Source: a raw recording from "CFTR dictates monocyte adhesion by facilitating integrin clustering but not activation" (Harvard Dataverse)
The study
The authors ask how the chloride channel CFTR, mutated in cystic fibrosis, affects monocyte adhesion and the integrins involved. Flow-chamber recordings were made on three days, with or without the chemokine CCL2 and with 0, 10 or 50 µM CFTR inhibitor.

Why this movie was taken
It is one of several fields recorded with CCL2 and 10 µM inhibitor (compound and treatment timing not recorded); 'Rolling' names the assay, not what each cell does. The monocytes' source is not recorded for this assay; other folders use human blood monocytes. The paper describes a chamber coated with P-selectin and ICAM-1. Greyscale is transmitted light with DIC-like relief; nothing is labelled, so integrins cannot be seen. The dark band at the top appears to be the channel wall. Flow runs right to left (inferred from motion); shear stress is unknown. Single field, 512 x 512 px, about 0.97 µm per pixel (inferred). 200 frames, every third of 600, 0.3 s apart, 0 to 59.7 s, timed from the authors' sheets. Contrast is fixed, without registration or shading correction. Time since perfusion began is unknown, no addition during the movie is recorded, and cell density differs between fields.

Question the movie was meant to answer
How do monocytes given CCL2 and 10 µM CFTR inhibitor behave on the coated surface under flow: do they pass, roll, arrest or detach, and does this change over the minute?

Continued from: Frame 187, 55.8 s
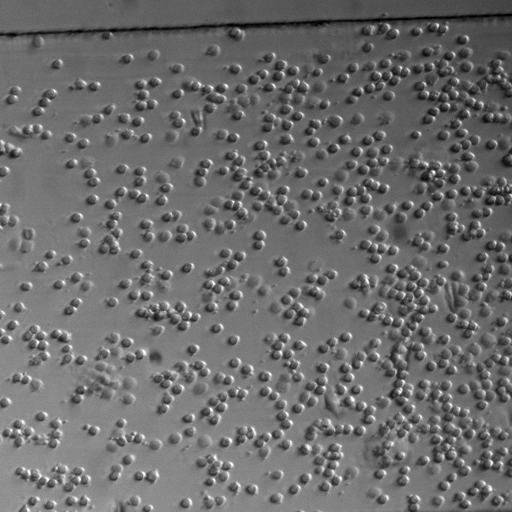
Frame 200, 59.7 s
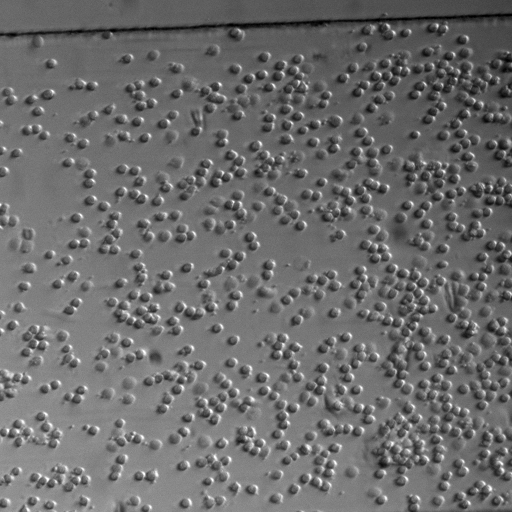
By the end of the minute the wall still brakes the monocytes unevenly and has not converted the population to arrest, but it has filled up. It carries roughly a fifth to a quarter more cells than at the start. Cells holding their place have risen only slightly, from about 300 to 330, so most of the gain is in cells that creep, pause or get pushed along.

The aggregate blurred at 55.8 s is in focus again by 56.1 s, as expected if it had lifted and come back down. It works slowly through residents for about 3 s, then jumps about 40 µm in 0.3 s to the downstream edge at 59.4 s, where it barely advances, leaving at least two cells behind. The pale cells it crossed have not moved, again fitting firm anchorage.

Another packed group barely advances until about 57.6 s, then opens and creeps at around 10 to 15 µm/s up to a round single cell that holds. In the crowded part, a dense column of monocytes waits beside the broad pale disc until 58.5 s, swells at 58.8 s and spreads across it between 59.1 and 59.7 s. It is still advancing at the end, so this is a collision in progress, not capture.

Two isolated pairs creep at 2 to 3 µm/s while single cells nearby stay fixed. Passing, rolling, arrest-like holding and occasional detachment thus coexist throughout. Whether CFTR inhibition sets that mix requires matched fields with CCL2 and no inhibitor.

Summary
Monocytes under flow divide between drag, which pushes them downstream, and adhesion, probably short-lived P-selectin bonds for rolling and β2 integrin grip on ICAM-1 for holding. Holding dominates. At any time about three quarters of the cells that can be followed stay put for several seconds, while about one in seven creeps at 1 to 6 µm/s. About half of the places occupied at 0 s still hold a cell, within 2 µm, at 59.7 s.

Aggregates moved in stop-and-go fashion, typically at 20 to 30 µm/s. They paused for up to a few seconds against residents or fixed bodies (15.3, 28.2, 50.1 s), then loosened or smeared forward at 50 to 150 µm/s (36.0 to 36.3 s), probably lifting into faster fluid. They shed some cells, swept others along and passed over pale cells that mostly stayed fixed. Individual cells were lost (38.4 to 39.3 s) and delivered (41.7 to 42.0 s).

The wall layer filled steadily, by roughly a fifth to a quarter over the minute. Cells holding their place rose only from about 300 to 330, so most of the gain is in moving or jostled cells.

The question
Partly answered. With CCL2 and 10 µM inhibitor, all four behaviours occur together. Some monocytes pass quickly, as in the smears at 26.4 and 36.0 to 36.3 s. Others creep at rolling-like speeds, although cell rotation is not resolved. Most hold, fitting arrest. Detachment is occasional and inferred, as at 38.4 to 39.3 s. Numbers change more than behaviour: the share of all cells keeping their place over 6 s slips only from about 70% to 62 to 65%, part of which may be crowding.

Other fields warn against crediting this mix to treatment. By the same measure about 65% of cells hold here, but 98% do in a second field with the same treatment. In two fields with neither CCL2 nor inhibitor, about 24% and 72% hold. With 50 µM inhibitor it is about 77% with CCL2 and 15% without. Holding therefore tends to be commoner with CCL2, but does not require it, and fields of one condition differ greatly. No field with CCL2 and no inhibitor was available, so no effect of CFTR can be judged. Integrin state is invisible; in other work CFTR-deficient monocytes failed at integrin clustering, not activation [PMC13685610].

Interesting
1. Pale monocytes usually survive collisions that displace some round ones (28.8, 37.5, 59.7 s). Among isolated cells, about 70% of the paler ones keep their place all minute, against about half of the sharp, round ones. They may be flattened and integrin-anchored. Moderately sure of the pattern, less of the cause; one pale, granular cell slipped at 52.8 s. Interference reflection imaging, activated-β2 antibody and β2 blockade would test this.

2. Aggregates store, shed and recruit cells, so contact may control motion as much as wall bonds do. Sure that they pause and break up; unsure whether cell-to-cell adhesion contributes. Blocking PSGL-1 or L-selectin, diluting the cells and tracking individually labelled monocytes would separate adhesion from crowding.

3. A broad pale disc about 45 µm across, present from the first frame, repeatedly gathers monocytes and lets them go: crowded around 33 to 36 s, emptier by 40 s, and overrun again in the last second. It may be an unusually spread cell, or a flaw in the surface that slows flow locally. Low confidence in its identity; the releases suggest an obstacle more than a trap. Staining it, longer recording and comparison with inert bumps of similar height would help.

